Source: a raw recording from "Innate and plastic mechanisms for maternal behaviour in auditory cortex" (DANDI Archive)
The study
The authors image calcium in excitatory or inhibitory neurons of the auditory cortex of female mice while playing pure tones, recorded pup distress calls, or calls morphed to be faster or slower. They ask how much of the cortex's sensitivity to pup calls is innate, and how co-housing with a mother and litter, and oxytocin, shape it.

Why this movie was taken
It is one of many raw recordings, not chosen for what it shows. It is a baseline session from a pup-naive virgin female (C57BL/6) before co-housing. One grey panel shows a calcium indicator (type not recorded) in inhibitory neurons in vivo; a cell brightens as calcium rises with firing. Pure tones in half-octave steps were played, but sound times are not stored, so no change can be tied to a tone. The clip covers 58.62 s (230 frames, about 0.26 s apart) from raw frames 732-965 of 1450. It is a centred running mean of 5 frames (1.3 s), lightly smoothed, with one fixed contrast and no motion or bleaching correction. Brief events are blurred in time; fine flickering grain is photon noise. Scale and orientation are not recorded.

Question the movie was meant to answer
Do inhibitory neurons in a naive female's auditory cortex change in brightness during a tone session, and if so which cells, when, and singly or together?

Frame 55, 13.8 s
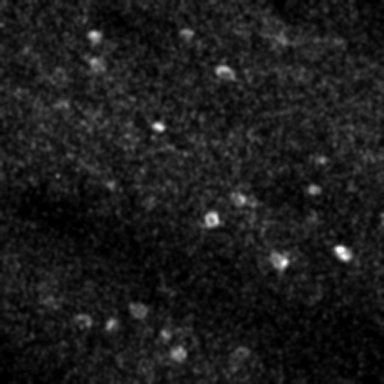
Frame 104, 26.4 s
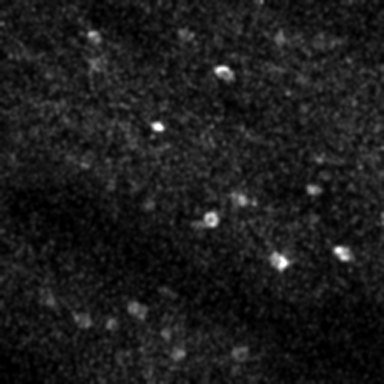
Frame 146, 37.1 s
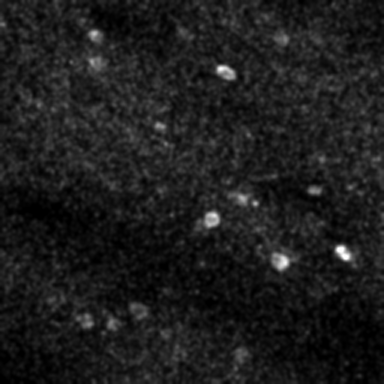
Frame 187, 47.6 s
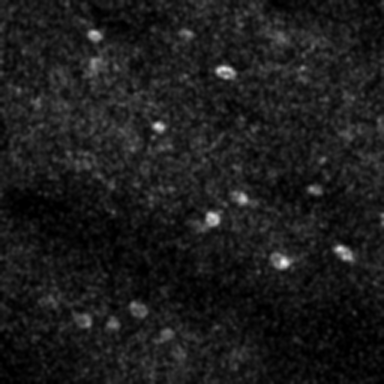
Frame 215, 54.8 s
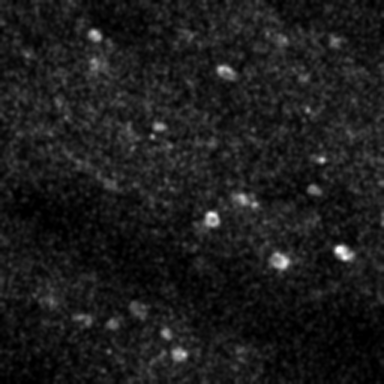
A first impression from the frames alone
One inhibitory neuron and the neuropil share a beat of about 5.1 s, but the cell's response varies strongly from beat to beat. Seen: the soma brightens strongly near 7.4, 12.5, 17.7, 22.5, 43, 53.5 and 58.6 s and only weakly to moderately near 28, 33, 38 and 48 s, on one grid. The neuropil rises on the same grid, while the lower partner of the pair does not follow. Inference: a regular external drive, probably scheduled sound, reaches the network each time, but this neuron is recruited on only some beats, as frequency tuning, state or adaptation would produce. The interval is close to 20 frames at the stated frame period, so a schedule or artefact tied to acquisition must also be excluded. One cell changing selectively and by different amounts argues against a pure artefact.

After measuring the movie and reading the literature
Inhibitory cell joins some beats of a schedule
In a mouse's hearing cortex the background tissue brightens about every five seconds, in step with the recording and probably with scheduled sounds, while one inhibitory nerve cell responds strongly on 7 of 12 beats and much less or not at all on the other 5.

What cannot be tested comes first: there is no sound log, no silent recording and no list of tone frequencies. Cause is therefore inferred throughout.

The first reader saw one neuron and its surroundings brighten on a shared five-second beat, with the neuron joining only some beats. The pixels confirm this. The upper cell and the neuropil repeat at 5.12 s, or 20 imaging frames. The cell responds strongly on 7 of 12 beats, partially on 2 and hardly at all on 3. Of 16 cells measured, it alone locks to the beat after correction. The neighbouring lower cell does not, and its one large rise falls at 28 s, when the upper cell is silent. Strong responses are clipped by the display, so only strong against weak can be judged, not fine grading.

The signal belongs to the cell: registration and neuropil subtraction leave it, and the spot keeps its place and size. The excerpt and its averaging do not create the beat. Noise passed through the same running mean does not reach the observed strength in the tone movies, although the averaging does blur onset times.

The beat is not peculiar to this animal. In 6 of 6 movies the best neuropil period is 20.0-20.25 frames, weakest in the one pup-call movie. In 5 of 5 tone movies, from three mice, it peaks at frames 2-4 of each 20-frame cycle counted from the start of recording. An internal rhythm would not restart with the microscope. A trigger given every 20 frames would, and the record says tones were played. An acquisition artefact would share that timing, and dim bands of the image do beat slightly, but it should not vary several-fold or spare most cells. Scheduled sound is my reading at about 0.93.

Why the neuron skips beats is less certain. Tones change in frequency, and a selective cell would answer some and not others. Its response is not simply proportional to the neuropil: it is strong at 53 s, on a modest neuropil beat, and partial at 38 s, on a large one. But the two correlate in part (0.45-0.61), so shared gain or brain state contributes or may suffice, and variability to identical tones is well documented. A search for a repeating nine-tone order was inconclusive. I put tuning at about 0.6.

The biology is ordinary. Fixed-interval tones and frequency-selective inhibitory cells are standard; the source paper could not be opened. The remaining gain is practical: the unrecorded trial cycle of these files can be recovered from the neuropil. A second cell that may be suppressed did not survive correction.

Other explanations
1. Trial-to-trial variability, brain state or shared gain (about 0.33): not excluded; the partial correlation with neuropil beat size favours some shared gain. Simple progressive adaptation is unlikely, since clipped-level responses return at 43, 53 and 58 s.
2. Acquisition-locked artefact (about 0.03): the frame lock and the dim-band beat fit it. Against: beat size varies several-fold, 3 of 12 beats leave this cell unchanged, and 15 of 16 cells do not lock after correction.
3. Motion or focus (about 0.03): not supported by registration or spot size; depth motion cannot be excluded from one plane.
4. Neuropil contamination making the cell signal (under 0.02): subtraction leaves it.
5. Intrinsic 5 s rhythm (about 0.01): would not keep phase with raw frame 0 across three mice.

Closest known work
Nearest opened: PMC10345144 (passages). Two-photon imaging of auditory cortex with pseudo-random tones at a fixed 3 s interval, neuropil correction and a frequency-selectivity index; the study covers PV, VIP and SOM cells. Same: cells scored for frequency selectivity on a fixed schedule. Differs: stimuli logged, cell class known, noise damage studied.
PMC4460767 (passages): VIP and PV cells patched in auditory cortex have tonal receptive fields. Differs: spikes, anaesthetised.
PMC12685297 (passages): high trial-by-trial variability to the same tone; says A1 inhibitory cells are generally less frequency selective. Supports the rival.
PMC7331716 (passages): soma and ring neuropil treated separately in tone imaging.
Left as new: only the recovered 20-frame trial cycle for these files, a practical detail and not a biological finding.

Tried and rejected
Repeat of the population pattern every nine beats: 0.26 here, 0.00, 0.06, 0.07 and -0.20 in the other tone movies, 0.045 pooled over 7 pairs; inconclusive. The same for the upper cell alone: 3 of 3 pairs match, chance 0.11. Running mean as a source of the period: white noise passed through the same running mean reaches the observed fold with p=0.001-0.002 in the five tone movies and 0.04 in the pup-call movie, so not the cause. Half-period table rejected as a control, because its baseline overlaps the response. Dark bands as off-tissue blank: rejected. Onset order of cell and neuropil: unsafe with a 1.3 s average. Repeated frames: none.

